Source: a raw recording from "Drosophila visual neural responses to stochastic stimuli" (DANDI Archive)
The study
The authors imaged neurons of the motion-detection circuit in the optic lobe of living fruit flies during visual stimulation. They altered ion channel expression in single cell types to ask how the timing of excitatory and inhibitory inputs relates to the speed tuning of motion detection. Mi1 is a medulla neuron that excites T4, the direction-selective cell for moving light edges.

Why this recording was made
It is one of many in the collection, from a female control fly with no manipulation listed (Mi1_GC6f), for comparison with flies whose Mi1 cells were altered. One panel shows two-photon fluorescence (930 nm excitation) of GCaMP6f in Mi1, brighter when calcium rises. The excerpt is raw frames 9969-10748 of 11368, 4 averaged per frame, about 0.31 s apart, 0 to 59.69 s of clip time at the stated 13 Hz (the series header says 3 Hz, taken to be an error). Spatial scale, orientation and the stimulus during the clip are not recorded. Smoothing is 1 px and contrast is fixed within this movie. Frames appear already motion-corrected; 103 raw frames were moved back, so black margins and jumps can be artefacts. Stripes or uniform flicker are probably stray stimulus light. Bleaching is uncorrected. The clip was not chosen for its content and may be uneventful.

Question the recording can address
Does Mi1 fluorescence change over this minute, and if so where and when, apart from noise, movement and stray light?

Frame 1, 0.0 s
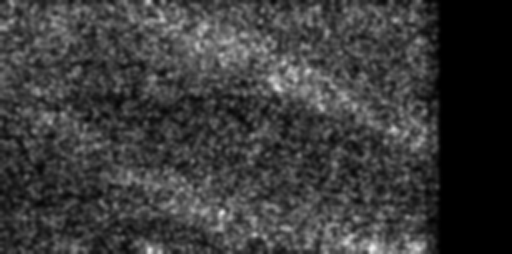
Mi1 neurons repeat once per column across the medulla, each carrying the signal from one point of visual space. From other work, L1 releases glutamate that inhibits Mi1 through a chloride channel; brightening hyperpolarises L1, lifts that inhibition and depolarises Mi1, calcium enters its terminals, and Mi1 releases acetylcholine onto T4 dendrites in layer M10. The glutamate channel is not the only route: Mi1 keeps its response to brightening when it alone loses that channel, and GABA receptors also contribute (PMC6845231). T4 compares this excitation with differently timed inputs from neighbouring columns, so the time course of Mi1's response helps set which speeds T4 prefers. This control fly shows the unaltered Mi1 calcium signal, read out by GCaMP6f.

Here the Mi1 arbors form two roughly parallel, oblique bands of higher fluorescence separated by a dimmer zone, as expected when many columns branch in the same medulla layers and send only thin neurites between them. Mi1 is known to branch in M1, M5 and M9/10, but without a recorded orientation I cannot say which band is which. The signal is weak and grainy: the bands stand only modestly above their surroundings, and isolated bright specks are as likely to be photon noise as active terminals. No individual column can be resolved. One frame gives no baseline, so whether these cells are resting or responding remains open; later frames must show a rise confined to the bands, rather than across the whole field, to indicate calcium entry.

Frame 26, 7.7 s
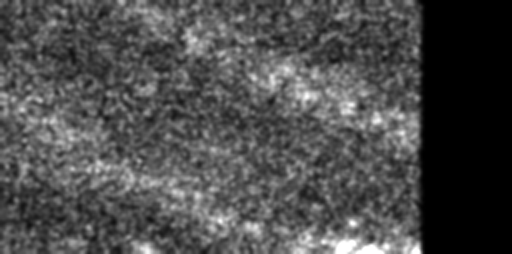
Mi1 probably gives a calcium response at the end of these eight seconds, mainly in the lower arbor layer. That layer holds steady from 1.8 to 4.9 s. It then rises to about 65% above that level at 7.1 s, measured above the haze beside it, and is still about 40% above at 7.7 s. The upper layer rises by only about 15%. The rise runs along the whole visible lower layer, so many columns take part, as a widespread change in light would cause. It begins as the horizontal stripes of stray stimulus light, present from about 1.8 to 6.5 s, disappear, so the stimulus probably changed then. Stray light spread evenly along the scan would not favour the arbors; a shift in depth could, and one event cannot exclude it.

The arbors themselves are now better defined. Several bright spots return at nearly the same places along the upper layer, so at least some are probably real varicosities or dense terminal branches; my first note gave noise too much weight. A thin process leaving that layer toward the other appears at 1.2 s and again at 6.5 s, probably a Mi1 neurite linking layers within a column.

The cut-off patch at the lower edge continues the curve of the lower layer and brightens with it at 7.1 to 7.7 s, so it is probably part of the same arbors.

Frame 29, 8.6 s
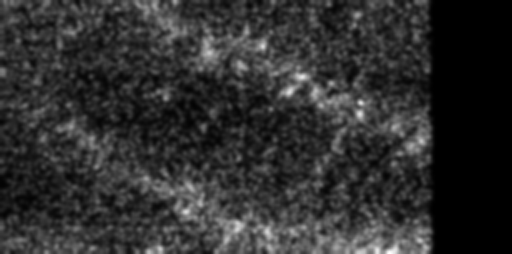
Mi1's rise in the lower arbor layer is over: that layer falls back to near its earlier level by 8.3 s. A decline over about a second from the 7.1 s peak is plausible for GCaMP6f following a brief calcium entry. By 8.6 s the zone between the two layers and the tissue outside them are much darker, while both arbor layers keep their brightness above it. A drop in Mi1 calcium should mainly dim the arbors, so this second change is less stray light.

Against this darker background, the thin process leaving the upper layer toward the other reappears, strengthening its reading as a Mi1 neurite. Clumps in the upper layer brighten at 8.3 s and ease by 8.6 s, a change too brief and small to call a response.

The patch at the lower edge loses much of its brightness by 8.0 to 8.3 s, together with the lower layer and before the side margin narrows. This fits the same calcium decline better than sideways drift, although a shift in depth remains possible.

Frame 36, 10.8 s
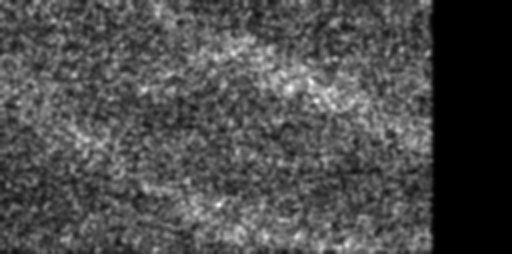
Mi1 shows no clear calcium response in these two seconds; both arbor layers stay near their resting brightness. They look less distinct by 10.8 s mainly because the zone between them has brightened. That zone contains mostly thin neurites, so a lift there as large as in the arbors fits returning stray light better than calcium entry. The background also rises in broad strips at 8.9 s and falls again in places by 9.2 s.

The neurite beneath the upper layer supports this. All or part of it can be followed through 10.5 s, but it is lost at 10.8 s, when the layer's spots also blur. Haze, noise and a small tissue movement could hide it without any fall in Mi1 calcium.

The lower patch is bright at 8.6 s and at 10.2 to 10.5 s, and largely disappears at 10.8 s as a thin dark margin appears along that edge. The lower layer does not change with it this time, so movement across the edge or focal plane is the likelier explanation.

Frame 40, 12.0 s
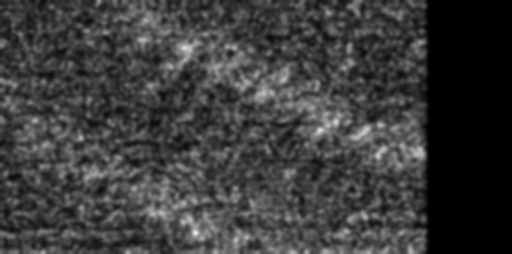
Mi1 arbors flash into sharper view, then the tissue moves; neither is convincing as a calcium response. At 11.1 s both layers carry compact bright spots, and the lower one narrows to an almost continuous line. Calcium entering Mi1 terminals could brighten both layers, but most of this contrast is gone by 11.4 s. GCaMP6f usually takes longer to dim, so a brief moment of stillness or better focus is likelier. The smeared margin at 11.4 s supports movement within the averaged frame, which would blur terminals.

At 11.7 s spots in the middle of the upper layer are bright again while the lower layer stays diffuse. That could be local activity, but it does not persist. By 12.0 s both layers have shifted together toward the lower edge, as only whole-tissue or registration movement would do, so brightness at one fixed place no longer follows the same terminals. The lower patch fades with this shift, supporting its movement explanation.

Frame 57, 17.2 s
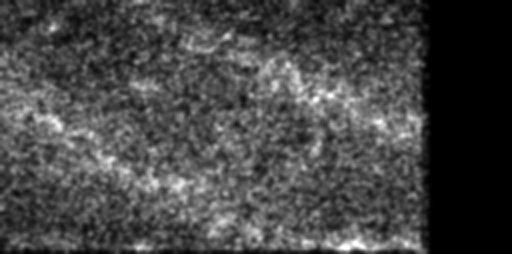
Mi1 shows a second probable calcium rise in the lower arbor layer, again as the stripes of stimulus light end. That layer is dim at 16.3 to 16.6 s, then stands about 40% above its recent level at 16.9 and 17.2 s, as a brighter, nearly continuous beaded line. It brightens along its whole visible length, while the upper layer gains about 10% at most. The first rise, near 7 s, had the same place, size and timing relative to the stripes. Two repeats favour a response of many columns to a change in the stimulus over a chance change of focus, though a tissue movement triggered by the same stimulus could still contribute. From other work, Mi1 depolarises to brightening; how the stimulus changed here is not recorded.

The lower patch is bright at 15.4 s, dims at 16.3 s as the layers slip toward that edge, and is bright again at 16.9 to 17.2 s. The last increase coincides with the lower layer's rise, so movement is probably not its only cause.

A short process hangs beneath the upper layer at 12.9 s and again, less completely, at 17.2 s, probably a Mi1 neurite passing in and out of the plane.

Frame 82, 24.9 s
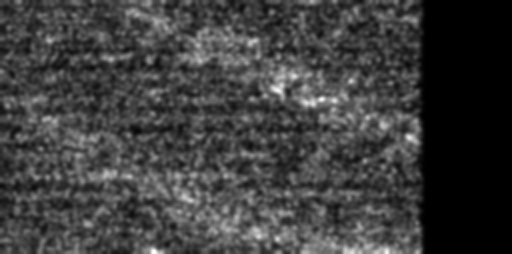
Mi1's lower arbor layer stays bright for a third frame, at 17.5 s, about 55% above its level before the rise, and is back near that level by 17.8 to 18.5 s. The response that began as the stripes ended therefore lasts roughly one second. No comparable rise follows before 24.9 s, although the tissue keeps shifting. Movement alone evidently does not make this layer brighten. When the stripes return at about 21.8 s, both layers lift only slightly.

One spot in the middle of the upper arbor layer, faint at 17.2 s, is bright by 17.8 s. It holds its place in the layer through 23.7 s and is more spread out by 24.9 s. Lasting this long, it is too persistent for photon noise and is probably a Mi1 varicosity or dense arbor that has come into focus. Calcium held high in one column would need continued depolarisation, because GCaMP6f fades in well under a second or so.

At 20.9 s, with the zone between layers dark, a long thin process runs from the upper layer most of the way to the lower, the clearest sign yet of a Mi1 neurite joining layers. It is lost again by 22.5 s as haze returns; stripes are strong by 24.9 s and probably help hide the lower arbors.

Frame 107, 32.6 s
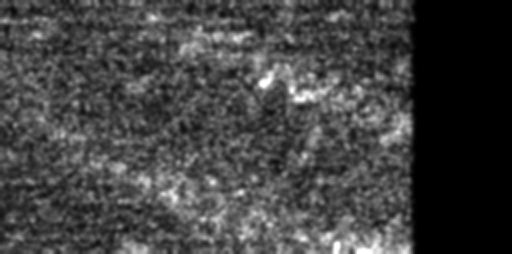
Mi1's lower arbor layer brightens a third time as the stripes end: at 26.8 s it is about 50% above its level during the stripes, at 27.1 s still about 40% above, and mostly down by 27.4 s. It partly rises again near 28.0 s. The upper layer changes by about 10%. Recurrence at about ten-second intervals, at the same step in the stimulus light, makes a calcium response across many columns the best explanation.

At 32.0 s, as stripes return, both layers brighten briefly, the upper one most at 32.3 s. This could be a response to that opposite step, but it coincides with sharpening of fine detail and movement, so it is less secure.

Fixed anatomy also becomes clearer. Two neighbouring spots in the middle of the upper layer recur at nearly constant spacing in most frames and shift together with the tissue by 32.6 s, so they are probably varicosities or dense arbors of Mi1 cells. At 27.4 s the pair is lost while both layers become smooth bands against a darker surround. Calcium rising across columns should not erase the brightest terminals, so less stray light plus blurring explains this better. At 30.2 s haze lifts mainly the lower half, including tissue between layers, unlike arbor activity. By 32.6 s a short process, probably a neurite, is visible beneath the pair.

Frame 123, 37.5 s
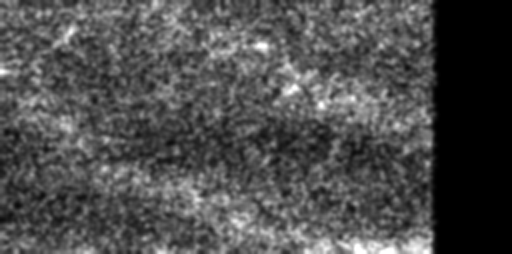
Mi1's lower arbor layer begins to brighten again at 37.5 s, about a third above its recent level, soon after the stripes end at about 36.9 s. This is the fourth such rise and fits a recurring calcium response to the stimulus. The upper layer does not rise with it yet.

The bright pair in the upper layer follows focus rather than this response. It is already lost in the diffuse layer at 33.5 s, when stripes fill the field and the tissue has shifted sideways. GCaMP6f could fade in that time after a brief transient, but the simultaneous movement makes loss of focus, with stray light, likelier. By 37.5 s two spots matching the pair are visible again, less bright, with nearly the same spacing and displaced by about as much as the image margin. A faint process beneath them has moved likewise, supporting its reading as a Mi1 neurite. At 36.0 s both layers form smoother bands, but striping and blurred terminals argue against many columns activating together then.

The lower patch nearly vanishes at 33.5 s, then fluctuates and is bright at 37.5 s, again with the lower layer. Depth changes probably cause some of its fluctuation, but calcium is now a good explanation for this last increase.

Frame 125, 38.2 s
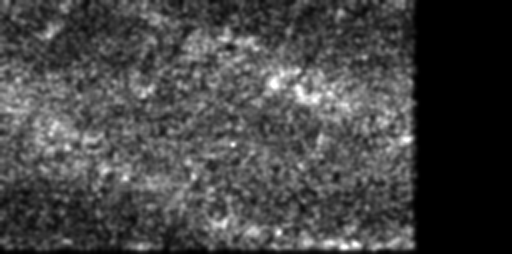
Mi1's fourth rise continues: the lower arbor layer stays about a third above its earlier level at 37.8 s and is still raised at 38.2 s, although it looks diffuse and patchy. It therefore lasts most of a second despite a sideways shift of the tissue in between, as expected of a calcium signal and less easily explained by a moment of good focus. The upper layer is raised by only about 10 to 15%. If both layers belong to the same cells, calcium or the indicator signal is stronger in the lower one.

The two neighbouring varicosities in the middle of the upper layer look brighter and fuller by 38.2 s, when much of the tissue outside that layer is darker. Averaging noise, a small depth change or a weak share of the same response could produce this.

The pair, the neurite beneath it and the image margin all shift by similar amounts, mostly by 37.8 s. The registration step may therefore have displaced nearly stationary tissue, which weakens my earlier use of sideways shifts as evidence for lost focus. The neurite's continued visibility also argues against a large depth change there. The lower patch narrows to a thin rim because a margin now covers part of it.

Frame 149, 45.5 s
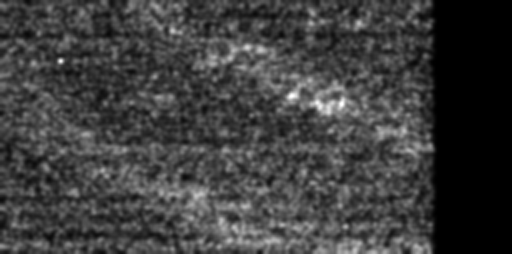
Mi1's fourth rise fades smoothly, with the lower arbor layer back at its resting level by 39.1 s. It then shows no sustained rise through 45.5 s, including when the stripes return at about 41.8 s.

The paired varicosities in the upper arbor layer are dimmer by 39.4 s and merge into a smooth band at 40.6 s. A brief GCaMP6f transient could fade that fast, but the pair returns at 43.1 s along with fine structure elsewhere: a chain of spots along the upper layer, a crisper lower layer and the neurite beneath. The total light from each layer changes little, so better focus or less movement is likelier than calcium. The doubled margin at 41.8 s shows a shift within that averaged frame, which would blur terminals.

The neurite runs further toward the lower layer at 44.3 s, supporting its reading as a Mi1 process linking layers. By 45.5 s it is lost and the lower arbors are diffuse, yet the pair stays bright. Sustained local calcium could do this, but so could a slight tilt or depth change, and the stripes help hide the fainter parts.

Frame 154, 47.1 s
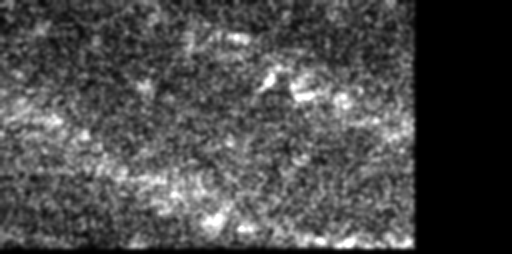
Mi1 gives its strongest calcium response so far, again as the stripes end. The lower arbor layer rises about a third above its resting level at 46.8 s and about 80% above it at 47.1 s, when a chain of spots stands out along it. The upper layer gains about a quarter: the paired varicosities and a third spot beside them also brighten. Depolarised Mi1 cells should show calcium in both layers, and GCaMP6f can rise this fast. The zone between brightens less, so stray light alone is a poor explanation. This is the fifth rise at the end of a striped period, and all five recur at about ten-second intervals, so the response is very probably tied to the stimulus.

Focus may add to what is seen. The margins widen through the same period, and the spots sharpen as well as brighten; a short process reappears beneath one of the pair. Sharpening alone should redistribute light within a layer rather than nearly double its total, although a change of depth could bring in more labelled membrane.

The lower patch stays a bright rim although a margin now borders it. It probably belongs to the same responding layer.

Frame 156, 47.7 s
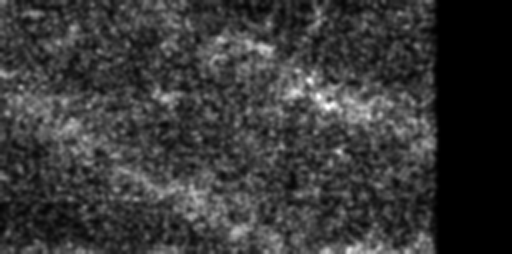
Mi1's response in the lower arbor layer is still at full strength at 47.4 s, about twice its resting level, even though the layer's separate spots have blurred into a broader, smoother band. The doubled margin shows that the tissue or image shifted within that averaged frame. If sharper focus had caused the brightening, blurring should have reversed it; the light is instead kept and spread out, which favours calcium. By 47.7 s the layer has fallen to about a quarter above rest. GCaMP6f could partly decay this fast after a brief calcium entry, though the renewed movement may exaggerate the drop.

Much of the surrounding tissue, including the zone between layers, also darkens by 47.7 s, so less stray light contributes to the change in appearance but not to the layer's fall relative to its surroundings.

The paired varicosities in the upper layer dim but stay recognisable, moving with the tissue by about as much as the side margin. The upper layer as a whole has returned nearly to its level before the rise. The lower patch also turns from a bright rim to a softer, dimmer area.

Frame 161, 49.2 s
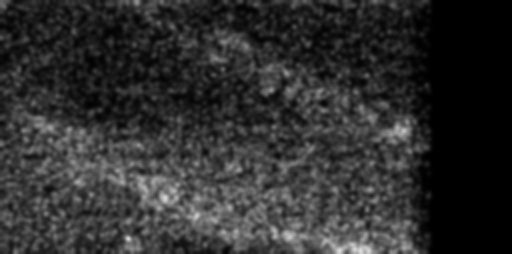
Mi1 shows no convincing calcium response: its upper arbor layer fades by 49.2 s, but the tissue above and below it darkens too. The half containing the lower arbors stays lighter, including part of the zone between layers, as expected if stray light left only part of the field. That alone should not erase the paired varicosities, which lose their contrast with their surroundings. They are bright at 48.0 and 48.6 s, weaker at 48.3 s and blended into the layer by 48.9 s. Falling calcium could do this, but the soft side margin at 49.2 s indicates movement within the averaged frame, so blur or lost focus is likelier.

A spot further along the upper layer, near the side margin, is bright at 48.3 s and again at 49.2 s. It may be another varicosity, but this flicker is not persistent activity.

The lower patch narrows to a rim while a margin borders it, then broadens when that margin disappears, which partly restores my edge-movement explanation.

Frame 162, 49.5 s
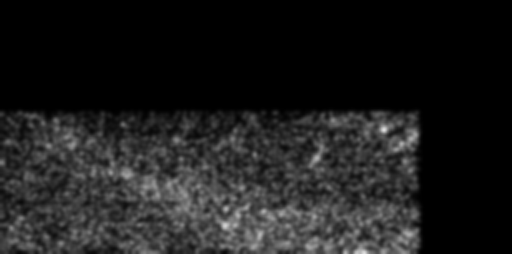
Mi1 activity cannot be judged across much of this field at 49.5 s, because a large black margin has removed most of the upper arbor layer, including the paired varicosities. This is missing image, not Mi1 falling silent. The surviving end of that layer and the diffuse lower arbors lie close to their 49.2 s positions despite the large margin. The registration has therefore probably returned tissue that moved far in the raw image; shifting stationary tissue this far should have displaced both layers. Head or brain movement by the fly is a plausible cause, but the frames cannot confirm it.

Between the layers, a short process is sharper than the faint one nearby at 49.2 s. It is probably a Mi1 neurite better aligned with the focal plane, though its different angle leaves its identity uncertain. The lower arbors do not brighten with it, so the frame gives no support for calcium rising throughout Mi1 cells.

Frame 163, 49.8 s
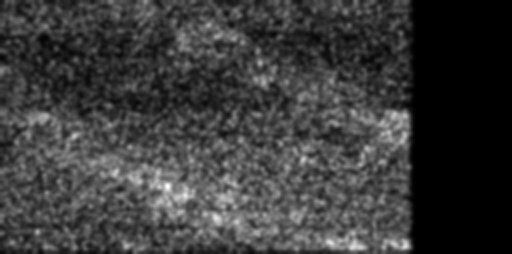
Mi1's upper arbor layer is back in view at 49.8 s, confirming that its loss was missing image rather than silence, but its activity still cannot be judged. The tissue darkens abruptly above a straight line where the margin ended at 49.5 s, and that line cuts across the end of the upper layer. Some raw frames in this average probably still carried the black margin, diluting the signal above it. The paired varicosities now appear only as a diffuse patch and a weak spot, which therefore need not mean that calcium fell.

The lower arbors lie below the line and can be compared more fairly. They form a somewhat brighter, patchy band through their middle stretch. Calcium entry is possible, but the short process between the layers has disappeared and the spots at the surviving upper end have blurred into a broader patch, so a change in depth or alignment is likelier. The bright lower rim adds no independent evidence for activity.

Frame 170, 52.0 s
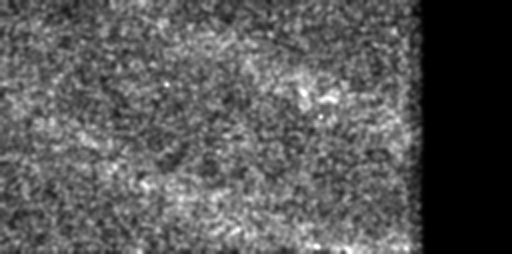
Mi1's upper arbor layer is clear again, and its most distinct arbor appears to be a branched structure sampled at changing positions or depths. At 50.2 s fine branches form a hook, with a neurite beneath. The hook is largely lost at 50.5 s while neighbouring branches and the neurite stay visible; it returns at 51.1 s, looks like a small ring at 51.4 s, and leaves an incomplete arc by 51.7 s. Calcium could light different branches in turn, but rapid changes of outline fit focus and movement better. The lower arbors stay diffuse and do not follow these changes, so whole-cell activation is unsupported.

By 52.0 s light between and around the layers has roughly doubled within one frame, while the arbors gain little above it. This is probably stimulus light, the brightest so far, and Mi1 has not yet visibly responded to it. Two bright spots remain near the hook's former arms, displaced about as much as the margin. Some spots I called separate varicosities may therefore be parts of one branching arbor. A fainter spot between the layers recurs through 51.4 s, perhaps a Mi1 side branch.

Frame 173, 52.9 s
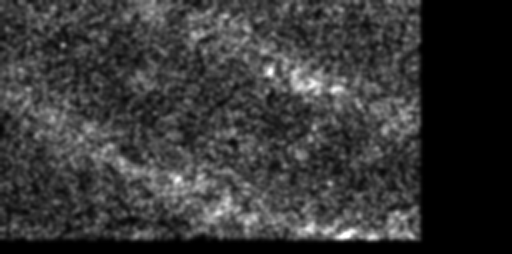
Mi1's lower arbor layer responds strongly again, and this time brighter stimulus light comes first. Stray light, which jumped at 52.0 s, is at its highest of the movie at 52.3 to 52.6 s; the lower layer roughly doubles above its surroundings by 52.3 s, stays there at 52.6 s and is still raised at 52.9 s. A rise within about 0.3 s of a brightening is what Mi1, which depolarises to light increments, should show. Background light added evenly cannot favour the arbors like this. The rise runs along the whole visible layer, so many columns probably respond together. The upper layer gains only about 10 to 15%.

Thin processes and spots between the layers sharpen too, and the hook returns as a near-closed ring at 52.6 s, so focus probably improves as well. It does not explain why only the lower layer's total light doubles.

By 52.9 s the background drops below its usual level, as the stimulus light dims, and the lower layer has fallen part of the way. Both layers have shifted away from the lower edge as its margin widens, and the ring becomes a patch. The lower patch stays bright against that margin, so edge movement alone does not explain it.

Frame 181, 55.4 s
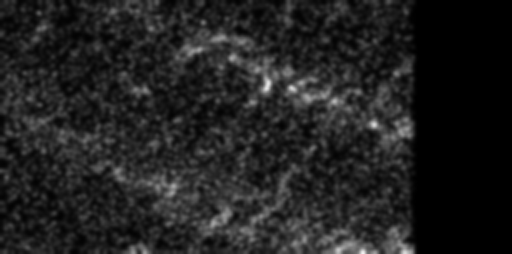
Mi1 returns to rest as most of the stimulus light goes off. By 53.2 s the background has fallen to about half its usual level for the movie, and it stays there, without stripes or flicker, through 55.4 s. Both arbor layers keep about their resting brightness above this darker background, so the lost haze was mainly stray light rather than Mi1 fluorescence. The lower layer's 52.3 s response is over by 53.2 s. Without changing light, neither layer shows a new rise.

The darker field exposes a neurite joining the two layers more completely than in recent frames. A short piece is visible at 53.2 s. By 54.5 s it can be followed from the upper layer about halfway down, and by 55.4 s the lower part is clearer, nearly reaching the lower arbors, while its upper end is faint. This could look like calcium travelling down the cell, but voltage should cross a neurite this short in milliseconds, so a plane tilting or shifting along it is likelier. It supports reading these processes as Mi1 neurites linking layers.

The upper layer changes similarly: its curved end narrows from a speckled band to a thin arc by 55.4 s, probably fine branches in better focus. Both layers are slightly dimmer then, which fits a small shift in depth.

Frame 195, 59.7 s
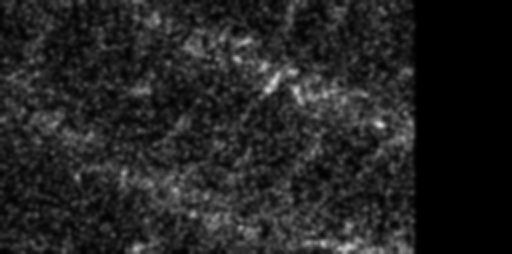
Mi1 ends the minute at rest: with the stimulus light still low, neither arbor layer shows a sustained rise, although both alternate between fine structure and smooth bands. At 56.9 s the upper layer shows bright spots, a ring-like arbor and a beaded neurite below. By 57.5 s these details are mostly lost and both layers become broader, smoother bands, and the same happens at 59.1 s. Each layer's total light stays nearly the same as its details come and go, so this is blur or lost focus and not calcium; the soft margin at 59.1 s supports movement within that averaged frame.

Branches return in between: the ring is an open cup at 58.2 s, and by 59.7 s a neighbouring spot has become a short, slanted process. This supports my reading of some spots as parts of branching arbors crossed at different depths.

This quiet stretch is a useful comparison. The tissue still moves and refocuses, yet the lower layer never repeats the rises of about 30 to 100% seen when the stimulus light was changing. Those rises, at the end of each striped period and after the bright step at 52.0 s, are therefore probably calcium responses to light. Small Mi1 responses may still be hidden, so quiet here does not mean silent.

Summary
Each medulla column has one Mi1 neuron, which carries brightness signals from one point in visual space to T4. From other work, brightening relieves L1's glutamatergic inhibition of Mi1, with GABA also contributing (PMC6845231). Mi1 then depolarises, calcium enters and acetylcholine release excites T4, and the timing of this response helps set T4's speed tuning.

Here Mi1 arbors formed two layers, joined by thin processes, probably neurites, clearest at 20.9 s and 54.5 to 55.4 s. Stripes of stray stimulus light came and went in a ten-second cycle, about five seconds on and five off. Each time they ended, near 7, 17, 27, 37 and 47 s, the lower arbor layer brightened along its whole visible length for about a second, peaking roughly 30 to 90% above its previous level. It doubled again at 52.3 s, just after the brightest light. Near 49.5 s the tissue probably moved far, and a black margin removed most of the upper layer. From 53.2 s the stray light was halved and steady, and neither layer rose again.

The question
Yes: Mi1 fluorescence changes, mainly in the lower arbor layer. It rose at all five stripe endings and after the step at 52.0 s, above the haze on the same image lines, so added stray light does not explain it. No other alignment of the five stripe endings to the recording before 52 s gave as large an average rise. The upper layer gained only about 10% on average. Focus and movement explain much of the coming and going of single spots, hooks and rings, but the rises did not follow the size of the image shifts, and at 47.4 s the lower layer peaked while its detail blurred. A calcium response to the stimulus is therefore the best reading. A tissue movement triggered by the stimulus cannot be fully excluded. At 49.5 s, signal is missing, not low.

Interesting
The lower layer responded far more than the upper. Thin processes continue outward past the upper layer, so the lower may be the M9/10 output layer, where Mi1 contacts T4, and the upper M5; confidence is moderate. In two other control flies both layers rose and fell closely together, so the weak upper response may be peculiar to this fly or plane. Imaging all layers in one plane with a calcium-insensitive red marker would tell.

Another control fly had the same ten-second light cycle, but its Mi1 signal rose when the stripes began. The stripes are probably faster flicker than the light between them. Which step excites Mi1 may depend on where its receptive fields lie or on the exact stimulus, which is not recorded. This is a guess; aligning the responses to the stored stimulus would test it.

The tissue moved most near 49.5 s. In other flies, octopamine changes the tuning of motion-sensitive neurons much as locomotion does (PMC4443275). Whether the fly's state altered the strong responses at 47.1 and 52.3 s is unknown; filming the legs would help.

